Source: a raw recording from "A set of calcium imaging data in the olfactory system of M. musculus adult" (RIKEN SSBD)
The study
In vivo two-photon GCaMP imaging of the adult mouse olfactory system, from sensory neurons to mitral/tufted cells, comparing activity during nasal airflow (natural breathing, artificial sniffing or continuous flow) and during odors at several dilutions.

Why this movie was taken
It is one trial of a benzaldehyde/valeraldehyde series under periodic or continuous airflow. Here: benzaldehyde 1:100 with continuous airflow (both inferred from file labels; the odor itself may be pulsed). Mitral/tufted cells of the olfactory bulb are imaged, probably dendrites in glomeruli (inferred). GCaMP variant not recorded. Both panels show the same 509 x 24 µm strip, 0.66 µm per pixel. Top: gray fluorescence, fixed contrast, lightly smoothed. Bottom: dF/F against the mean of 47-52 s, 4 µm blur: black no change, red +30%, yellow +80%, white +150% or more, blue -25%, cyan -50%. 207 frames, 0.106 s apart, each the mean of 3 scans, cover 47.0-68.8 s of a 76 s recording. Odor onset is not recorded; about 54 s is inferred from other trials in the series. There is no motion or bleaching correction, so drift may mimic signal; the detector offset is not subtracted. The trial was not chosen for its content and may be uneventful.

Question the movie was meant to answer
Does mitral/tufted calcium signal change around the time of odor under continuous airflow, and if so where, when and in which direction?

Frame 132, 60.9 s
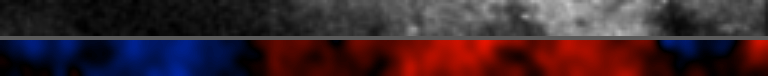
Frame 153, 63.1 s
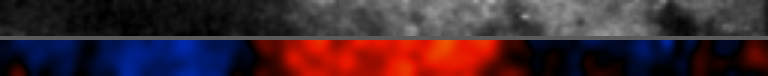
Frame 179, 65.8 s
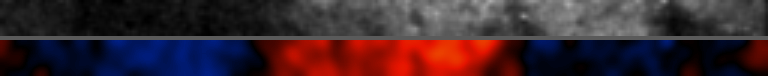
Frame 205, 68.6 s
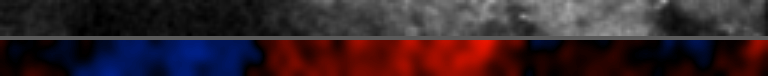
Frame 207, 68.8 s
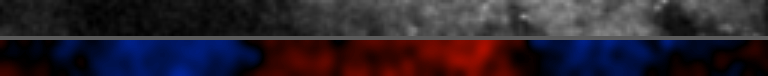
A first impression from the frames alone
A plateau builds only after the pulses stop. Seen: the signal falls to near baseline at 61.1-61.2 s, climbs again to 15-25% by 61.6 s and about 25-30% by 63.1 s, then fades unevenly through 68.8 s without the 0.6 s rhythm. It is a second rise, not a decay tail. Earlier bursts cleared within 0.3 s, so slow indicator cannot explain it. The notes report it in a repeat trial but not with valeraldehyde. Inference: an off-response, release from inhibition recruited by the pulses, odor retained in mucus, or sensory afterdischarge.

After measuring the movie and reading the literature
Delayed second glow after benzaldehyde pulses end
In both benzaldehyde trials available, one patch of mouse smell-processing dendrites dimmed briefly after a train of bursts ended, then brightened again within about a second and stayed bright for at least seven seconds, whereas in all four valeraldehyde trials the same patch dimmed below baseline; the cause is untested.

The claim cannot be given a cause here: no odor monitor, sensory-axon movie, air-only trial or benzaldehyde periodic trial was available. What is seen is the signal itself.

During benzaldehyde under continuous airflow, the central territory of this mitral/tufted strip shows bursts about 0.6 s apart from 54.8 to 60.6 s. After the last burst the right half falls to +5% and the left to -3.5% at 61.07 s; both are half-way back up by 61.4 s and average +27% and +21% over 63-65.5 s, against 1.5% baseline noise. All 112 sub-blocks rise. The inter-burst troughs predict only +3% at 64 s, so this is a second rise, as the first stage said. The repeat, 152, agrees in timing and profile (r 0.98) but barely fades. So 2 of 2 benzaldehyde movies show it, and 0 of 4 valeraldehyde movies: there the same dendrites sit at -10 to -18%.

Averaging three scans, blur and colour clipping cannot make a seconds-long rise; a 1-px shift changes it by under 0.5%; neighbouring territories do not rise. Movement in depth is untested directly, but would have to follow odor.

The after-effect's sign does not follow burst strength, because late valeraldehyde bursts are larger (+85% against about +62%). The plateau's spatial profile follows the tonic component of the benzaldehyde response better than its bursts (partial r 0.63 and 0.71 against 0.46 and 0.32). I therefore favour a slow benzaldehyde-linked drive that outlasts the train and re-emerges, at about 45%; residual odor or recovering sensory neurons would be its source, by inference.

Two results go against this. Burst amplitude stays near constant after 56.3 s, so adaptation of the pulsed input is not evident. And region E is suppressed only by benzaldehyde (-8% and -6%, against +1% in matched valeraldehyde trials) and recovers just before the rise, which suits release from an odor-specific inhibition, the main rival at about 30%. Persistent firing and leaking odor remain. Odor and trial order are confounded.

The record has no paper text and the source paper was not found; its Figure 8/S8 may plot these traces. The nearest paper opened, PMC13066794, reports long-lasting post-odor activity in the same compartment, usually inverted. Valeraldehyde agrees; benzaldehyde is an exception. Prolonged input after offset is also known (PMC8059884), and the odor 'afterimage' paper could not be opened. I class this as a new case of a known kind, from one territory and two trials.

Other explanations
1. Circuit unmasking or off-response (about 30%). For: region E is suppressed during the train in 2 of 2 benzaldehyde trials (-8%, -6%) but not in the 2 continuous valeraldehyde trials (+1%, +1.5%), and recovers at 60.5 and 60.9 s, before C rises (61.4 and 61.8 s half-rise). This is odor-specific inhibition released at the right time. Against: E is a different territory, and its link to C is untested. The generic form (any strong train recruits rebound) fails, 0 of 4 valeraldehyde.
2. Persistent mitral/tufted firing without input (about 15%). For: lasts seconds, no clear rhythm. Against: nothing here separates it from outlasting input.
3. Odor still delivered as a weak steady leak from valve or tubing (about 8%). For: no stimulus record. Against: pulse-following A goes below baseline.
4. Indicator decay, lateral drift, gain, averaging or colour artefact (about 2%): contradicted by re-rise, flat neighbours, gray panel, shift test and opposite sign after valeraldehyde.
5. Trial order: benzaldehyde trials are numbered 152-153 and valeraldehyde 156-159, so odor and order are confounded; not excluded.

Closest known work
Nearest opened: PMC13066794 (opened by passage): mouse mitral/tufted glomerular dendrites; post-odor activity lasts long after offset, with ON-responding glomeruli suppressed and OFF sets nearly mutually exclusive. Valeraldehyde here (4 of 4) agrees; benzaldehyde (2 of 2) is an exception, the strongly ON territory being positive again. That is all that is left as new, and the paper describes population tendencies, so exceptions may be in its data.
PMC8059884 (opened by passage): glutamate input onto mitral/tufted dendrites includes prolonged increases returning slowly after offset; supports outlasting input; no dip-then-rise in the passages read. Its references name Matsumoto 2009 (odor-induced persistent mitral discharge), not opened.
PMC3761593 (Patterson 2013, odor afterimage in the bulb): could not be opened; likely the nearest older report.
PMC6597857 (opened by passage): mitral excitation outlasting sensory input after one inhalation; different stimulus and time scale.
PMC3578271 (opened by passage): calcium OFF responses in juxtaglomerular neurons; different cells, transient.
PMC9352350 (opened by passage): benzaldehyde-sensitive dorsal glomerulus; no post-odor result in the passages.
PMC11908152, PMC3027679: no match. PMC4672005, PMC5719977: nothing relevant in the passages. PMC6397952: abstract only, decrement-selective mitral/tufted responses.

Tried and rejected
Decay tail from inter-burst troughs: fails about tenfold at 64 s in 153 and about five-fold in 152. Lateral motion: 1-px shift alters the C ratio by under 0.5%. Common-mode gain: neighbours do not rise. Residual 0.6-s rhythm: no clear peak. Burst-strength rebound: valeraldehyde bursts are larger and end in undershoot. My own earlier claim that benzaldehyde bursts shrink by half was wrong: peaks fall because the tonic level falls; peak-to-trough amplitude is about constant after 56.3 s. My earlier 'profiles do not discriminate' is refined: partial correlations favour the tonic map in 2 of 2, though with smoothed, neighbouring pixels that are not independent.

